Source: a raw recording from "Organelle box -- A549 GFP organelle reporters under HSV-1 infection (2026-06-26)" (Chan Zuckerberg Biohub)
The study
Live A549 human lung adenocarcinoma cells, each well carrying one GFP-tagged organelle marker, are left uninfected or given mCherry-tagged herpes simplex virus 1 (HSV-1) at MOI 3 and imaged on a spinning-disk confocal.

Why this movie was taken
It is one of 32 infected fields (wells B2, C2) filmed with this marker, alongside 9 uninfected fields (well A2); nobody chose it for what it shows, and it may be uneventful. Four panels show one field. Top left: GFP-tagged H2BC21, a chromatin marker (the archive's maximum projection, which may not span the cells' whole depth). Top right: label-free phase reconstructed from brightfield, one plane. Bottom left: the virus's mCherry, which fills infected cells, one plane. Bottom right: Hoechst (DNA), one plane. Seven frames, at 0, 3, 6, 9, 12, 15 and 18 h after virus was added; 0.352 µm per pixel. Cells can move, divide or detach unseen between frames. Fluorescence is shown at fixed contrast with gamma 0.7, and the brightest parts can saturate. Bleaching, drift and focus are uncorrected. Fields of one well may overlap and are not independent replicates.

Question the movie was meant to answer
Do chromatin, DNA stain, cell shape and viral mCherry signal change over 18 h after virus is added, and if so when and in which cells?

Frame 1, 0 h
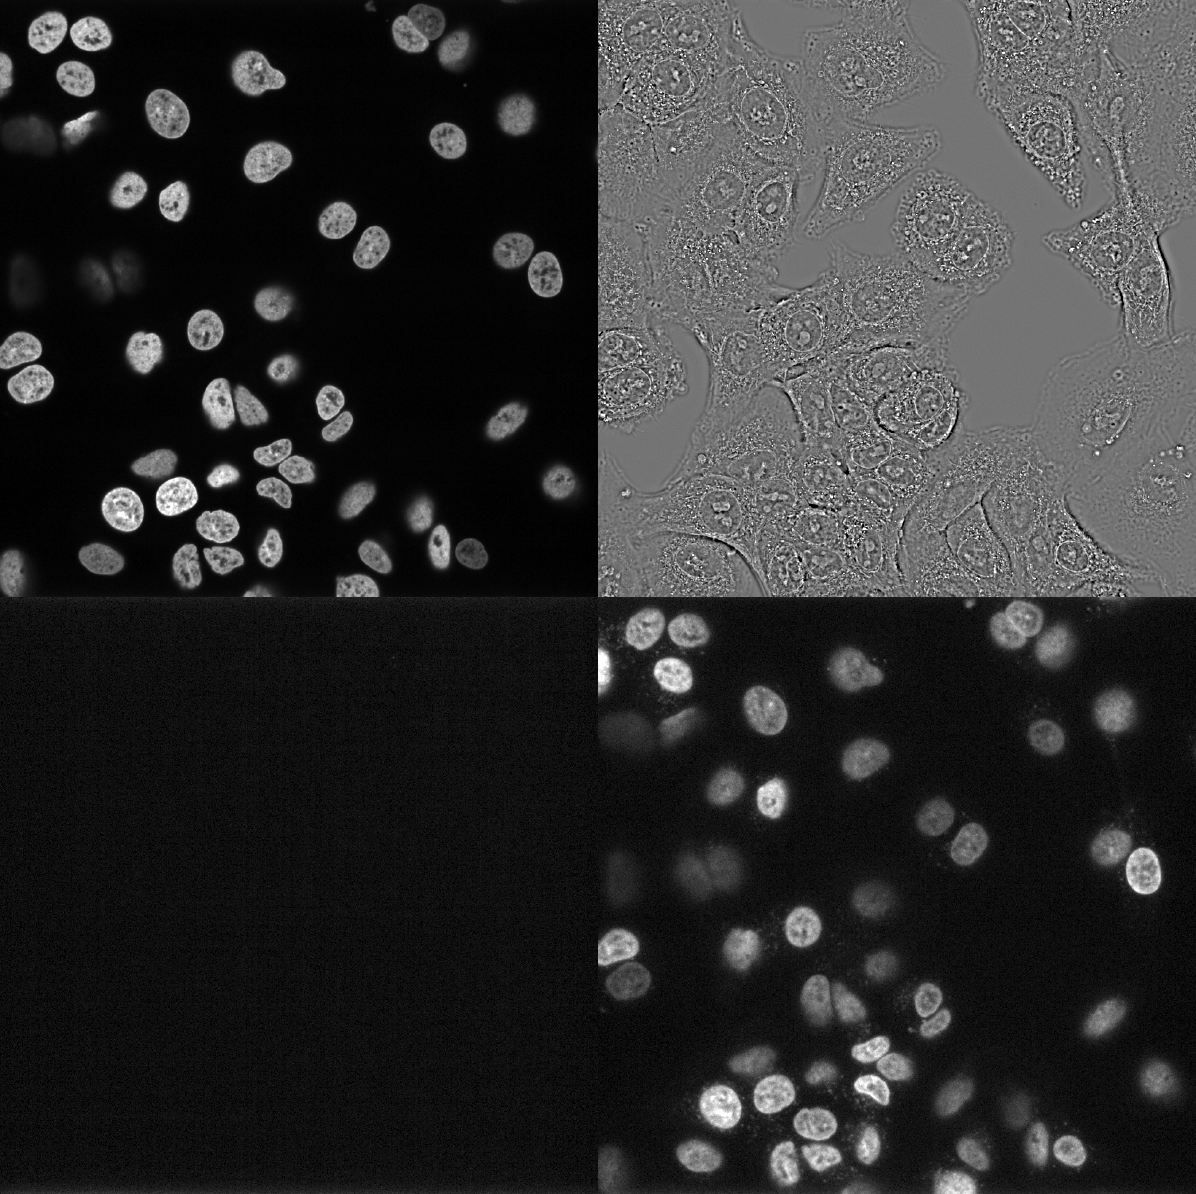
These A549 cells, from a lung epithelial tumour line, package their DNA around histones, and tagged H2BC21 built into those nucleosomes shows how the chromatin is arranged, while Hoechst reports the DNA itself. HSV-1 must reach this compartment: from other work, incoming capsids travel along microtubules to nuclear pores and release their genome, which is transcribed by host RNA polymerase II and replicated in compartments that grow and push host chromatin to the nuclear edge. The experiment asks when, and in which cells, that takeover appears, with mCherry reporting viral gene expression.

At 0 h the cells look like a healthy interphase population. H2B and Hoechst fill mostly smooth oval nuclei with a fine texture, interrupted by dark holes that match the dense nucleoli in phase, where ribosomes are made and chromatin is sparse. One nucleus carries a side lobe, probably ordinary variation in a tumour line. I see no clear mitotic figures. The cells are spread and attached, packed in one cluster and bordering bare gaps elsewhere. mCherry is at background everywhere, as expected before viral genes have been expressed; it cannot show whether particles have already bound. Hoechst brightness varies between nuclei, probably through DNA content, dye uptake and focal height.

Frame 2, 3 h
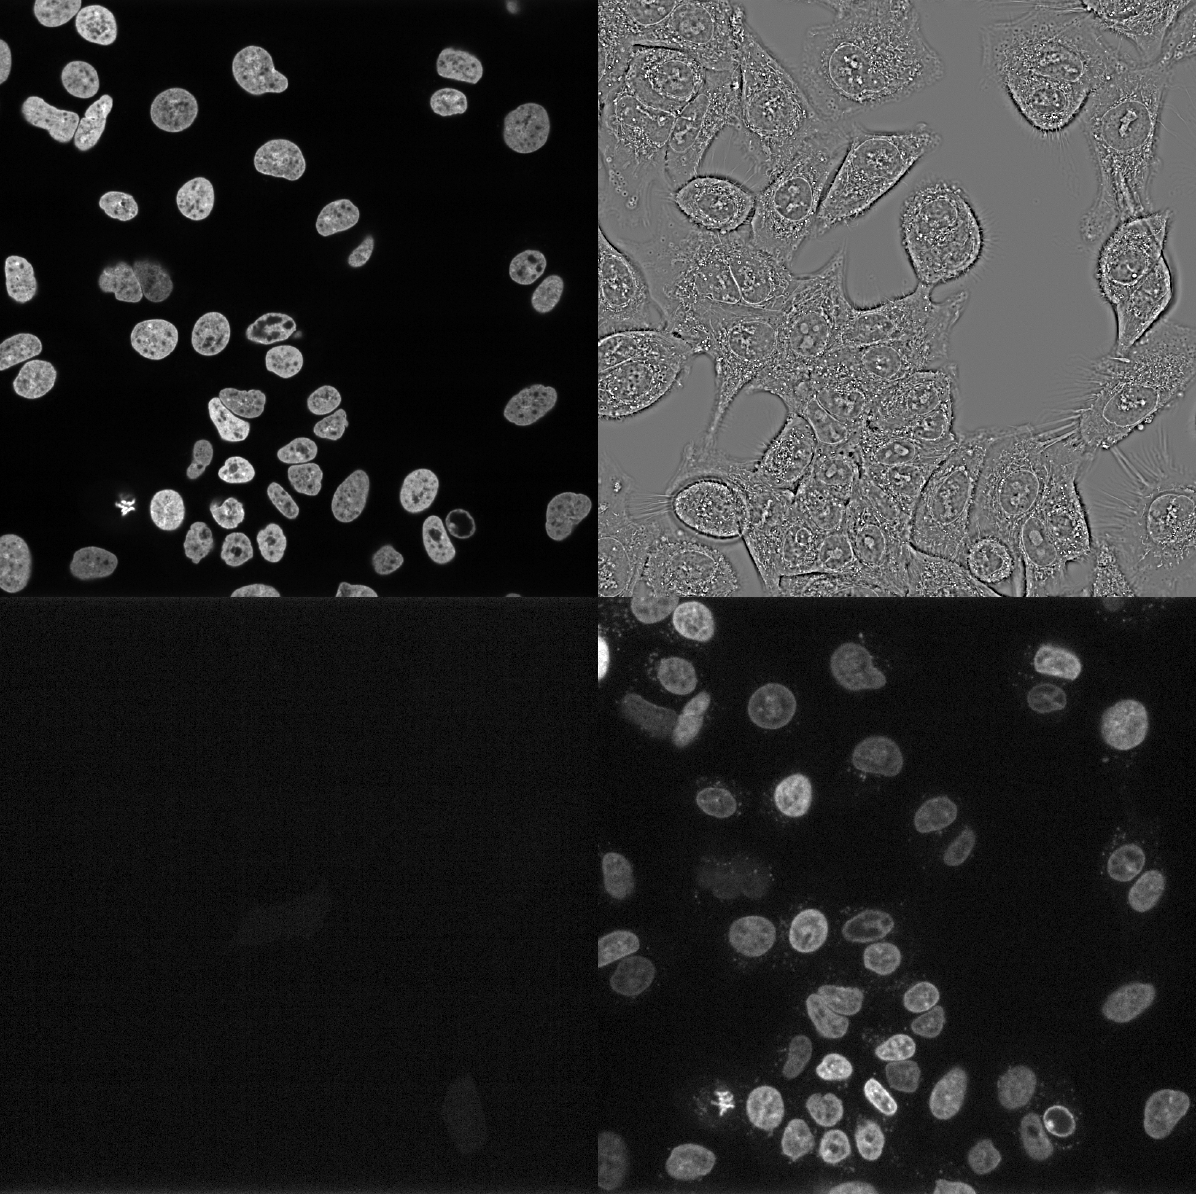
In two cells, the takeover of the nucleus is now probably visible. Faint mCherry has appeared in both, so viral genes are being expressed, and the same two cells have the most altered chromatin. In one, near the middle of the field, H2B surrounds several large holes; in the other, at the lower right, H2B and Hoechst have collapsed into a thin rim around an almost empty interior. Growing viral replication compartments would exclude host chromatin this way, with the two cells perhaps at successive stages. An apoptotic chromatin ring is an alternative for the second, but its mCherry favours infection. A third cell, at the right edge, may be just behind: its nucleus has several enlarged H2B holes and its mCherry is only a trace above background.

Most other nuclei keep ordinary texture and lack detectable mCherry, so infection is asynchronous or still below detection. One mCherry-negative cell at the lower left has condensed, star-like chromosomes in a rounded body with retraction fibres, probably prometaphase, so division continues. Some other cells have also pulled in their edges, which motility could explain. Sharper focus probably accounts for the crisper chromatin elsewhere.

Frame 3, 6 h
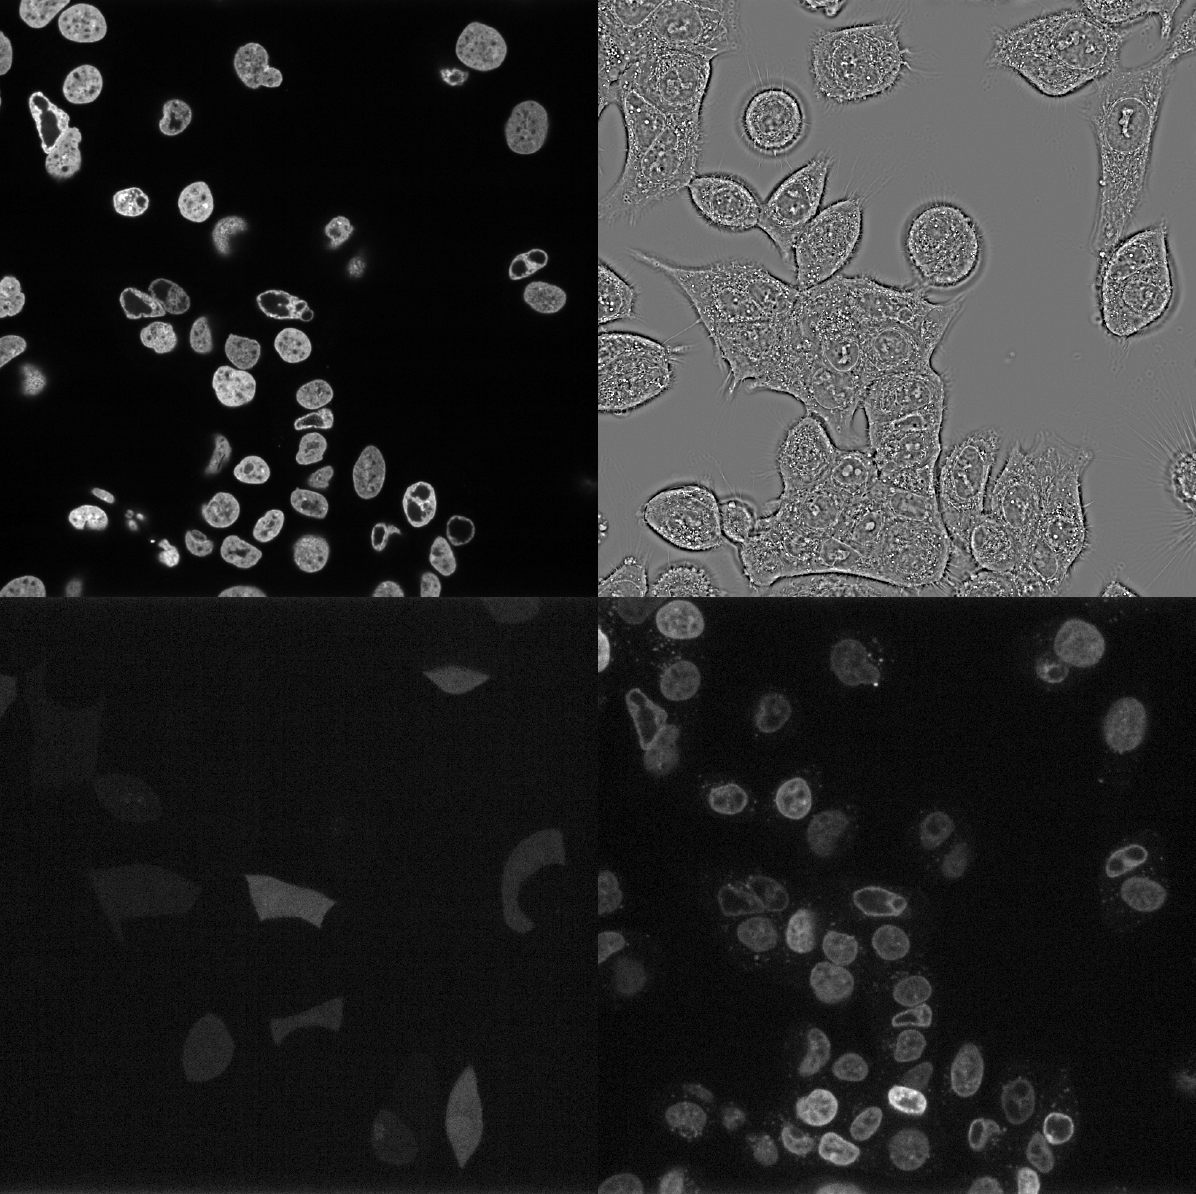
Infection has spread from two clearly infected cells to about a dozen, and host chromatin is being cleared from the interior of most of their nuclei. H2B and Hoechst now outline large voids in cells carrying faint to moderate mCherry, including the paired nuclei left of centre. The central cell's separate holes have become one dominant cavity as its mCherry brightened, supporting the idea that replication compartments grow and merge. The lower-right rim-like nucleus persists in an attached cell with rising mCherry, which weakens the apoptosis alternative. Unmarked neighbours beside infected cells still have textured nuclei, so timing differs cell by cell; viral dose or cell state could explain this.

Cell sheets have contracted and gaps have widened, with cell cover falling from about 82% of the field at 0 h to 60%. In two uninfected fields the cells instead spread to cover more area over the same 6 h, so the retraction probably belongs to infection. It includes rounded cells without detectable mCherry, which could be infected below detection or, individually, rounding to divide. Near the earlier mitotic cell, chromatin now lies in small fragments and clumps without mCherry, perhaps from a faulty division or cell death.

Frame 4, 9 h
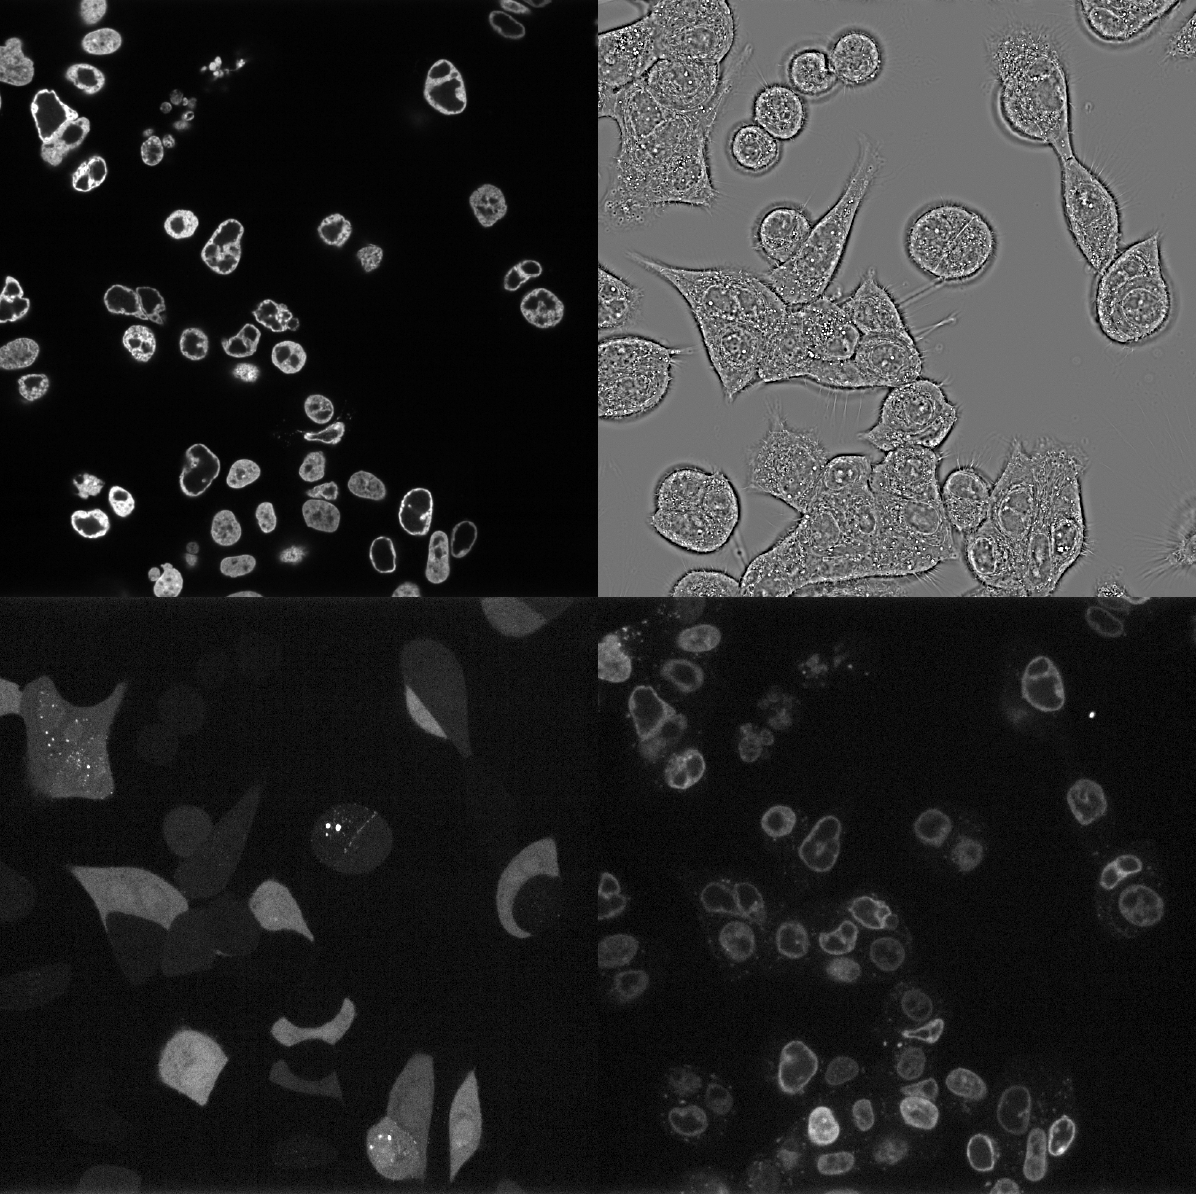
Viral takeover is now the common state: just over half the nuclei have a cleared interior, and mCherry is detectable in far more cells and brighter in those that had it at 6 h. Replication compartments probably keep enlarging, as the multi-holed lower-right nucleus has become one nearly empty cavity ringed by H2B and Hoechst. The central infected cell does not fit simple merging, because its cavity now looks smaller and crossed by chromatin, perhaps as its nucleus contracts or tilts.

Large holes also appear with almost no mCherry, as in the lower-left rounded group, and with none in an upper-left cell beside the star-shaped one, where H2B and Hoechst now ring an open centre. Chromatin clearance can therefore show before any reporter signal. Several nuclei in the lower cluster remain textured and mCherry-poor, keeping infection asynchronous.

More cells have rounded, probably from weakened adhesion, though some compact together. Near the top, two cells have apparently become four rounded ones with faint mCherry and chromatin in many small bodies, suggesting faulty divisions; apoptosis is an alternative. Bright mCherry puncta in a few cells are of unknown origin.

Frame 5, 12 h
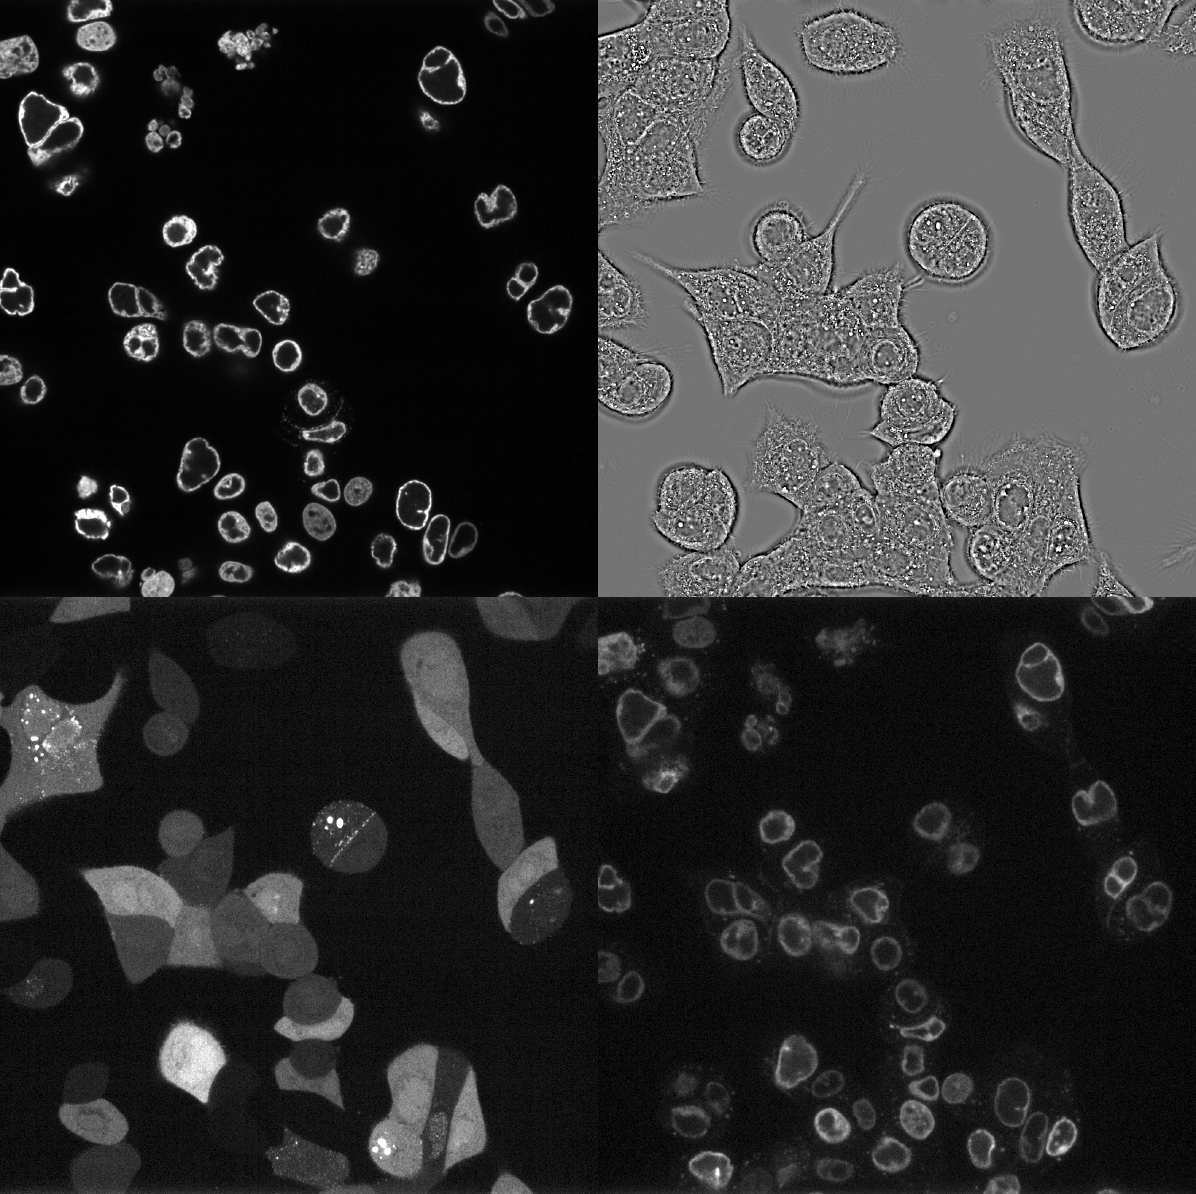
Infection is spreading through the cells that lagged. At the right edge, two nuclei now have H2B and Hoechst lining cleared interiors; at 9 h the upper one was still textured and the lower one already held several holes. The infected cell above them has raised its mCherry strongly, but the lower of these two remains dim, so clearance runs ahead of strong reporter signal. In the lower cluster several textured nuclei have hollowed, leaving only a few mCherry-poor holdouts. The large upper-right nucleus has lost most internal chromatin strands and keeps one thin partition, as expected if replication compartments enlarge and merge.

mCherry still steps sharply at cell borders, so neighbours have probably not fused. In the large rounded pair right of centre, puncta along the shared contact have brightened; viral or membrane cargo might gather there, but mCherry cannot identify it. Below the central cluster, fine H2B specks now trace arcs well outside the nucleus of a rounded cell, of unknown origin.

Near the top, two of the four cells with fragmented chromatin now appear as one oval cell, perhaps after failed cytokinesis. A third has re-spread and the fourth stays round. Their survival favours micronuclei from faulty division over apoptosis.

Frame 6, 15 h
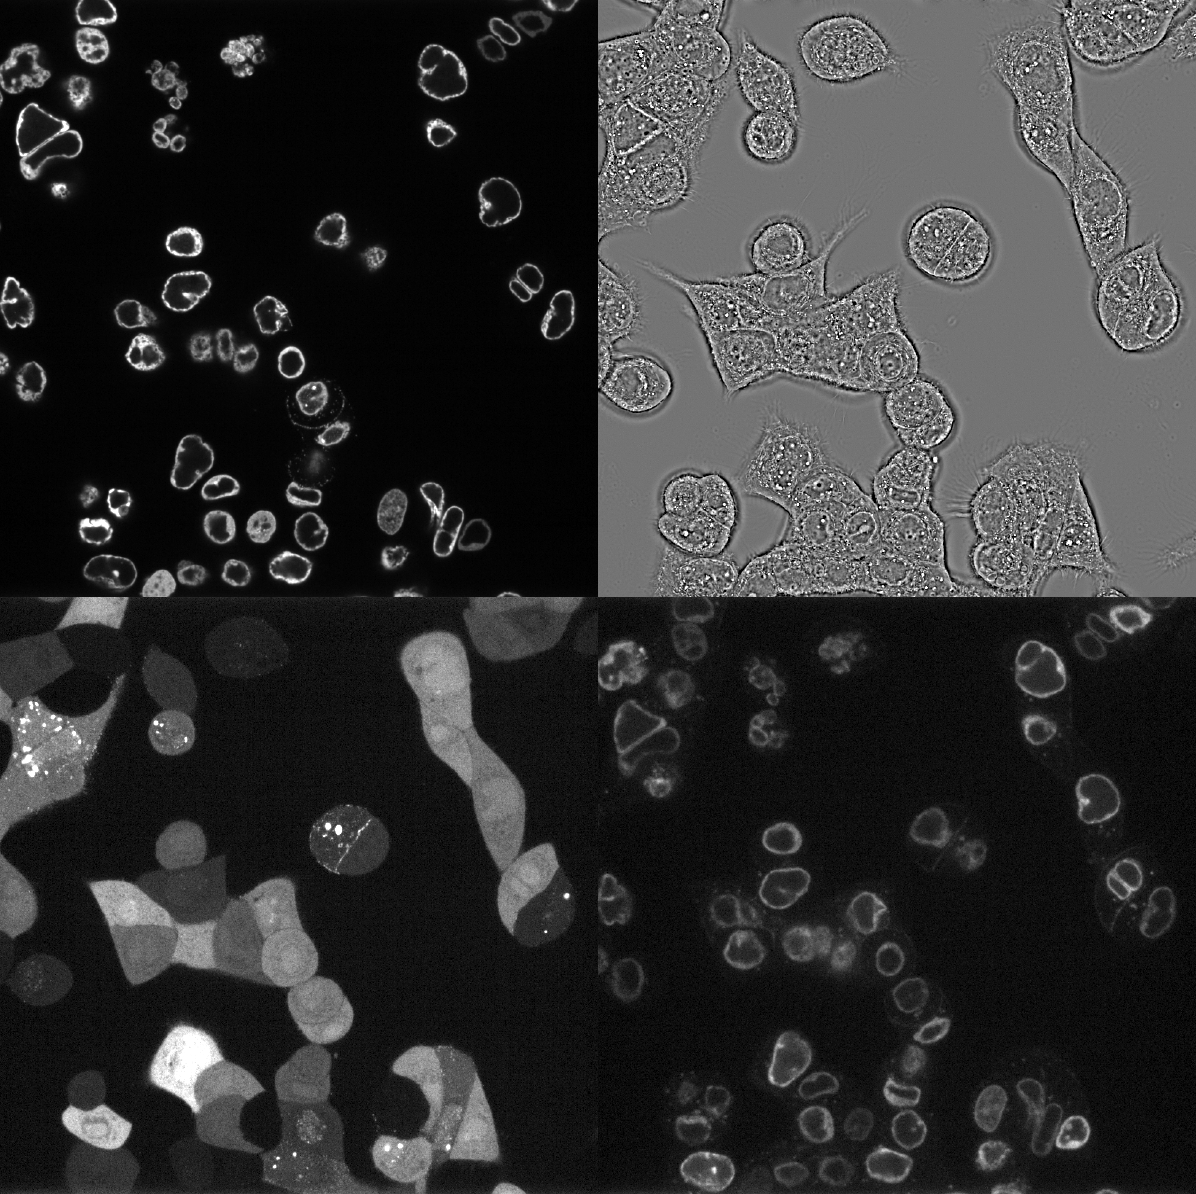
The takeover is deepening within infected cells and also reaching most of the remaining holdouts. In the lower cluster, a large nucleus that was textured at 12 h now has its H2B and Hoechst pressed into a thin rim, and mCherry has appeared in its cell, so both changed within one 3 h step. In two right-hand nuclei, cavities have consolidated: the large upper one's partition has opened in H2B, though Hoechst still traces it, and the heart-shaped one has rounded around a single void. Replication compartments merging and pressing chromatin outward would explain both.

Viral expression is catching up in cells that were dim, including the neighbour of the brightest cell and the long cell on the right. At least two cells in the lower clusters remain without clear mCherry and keep textured chromatin; whether they escaped infection or are restricting it is unknown.

In the rounded pair below the central cluster, mCherry has nearly evened out across what was a sharp step, while two nuclei persist. That qualifies my 12 h view: local fusion is possible, although independent expression or overlap could also explain it, and most other borders remain sharp. Puncta have grown in the star-shaped cell and appeared in a small rounded one, perhaps mCherry aggregates or lysosomal deposits. Most cells remain attached, with no widespread lysis.

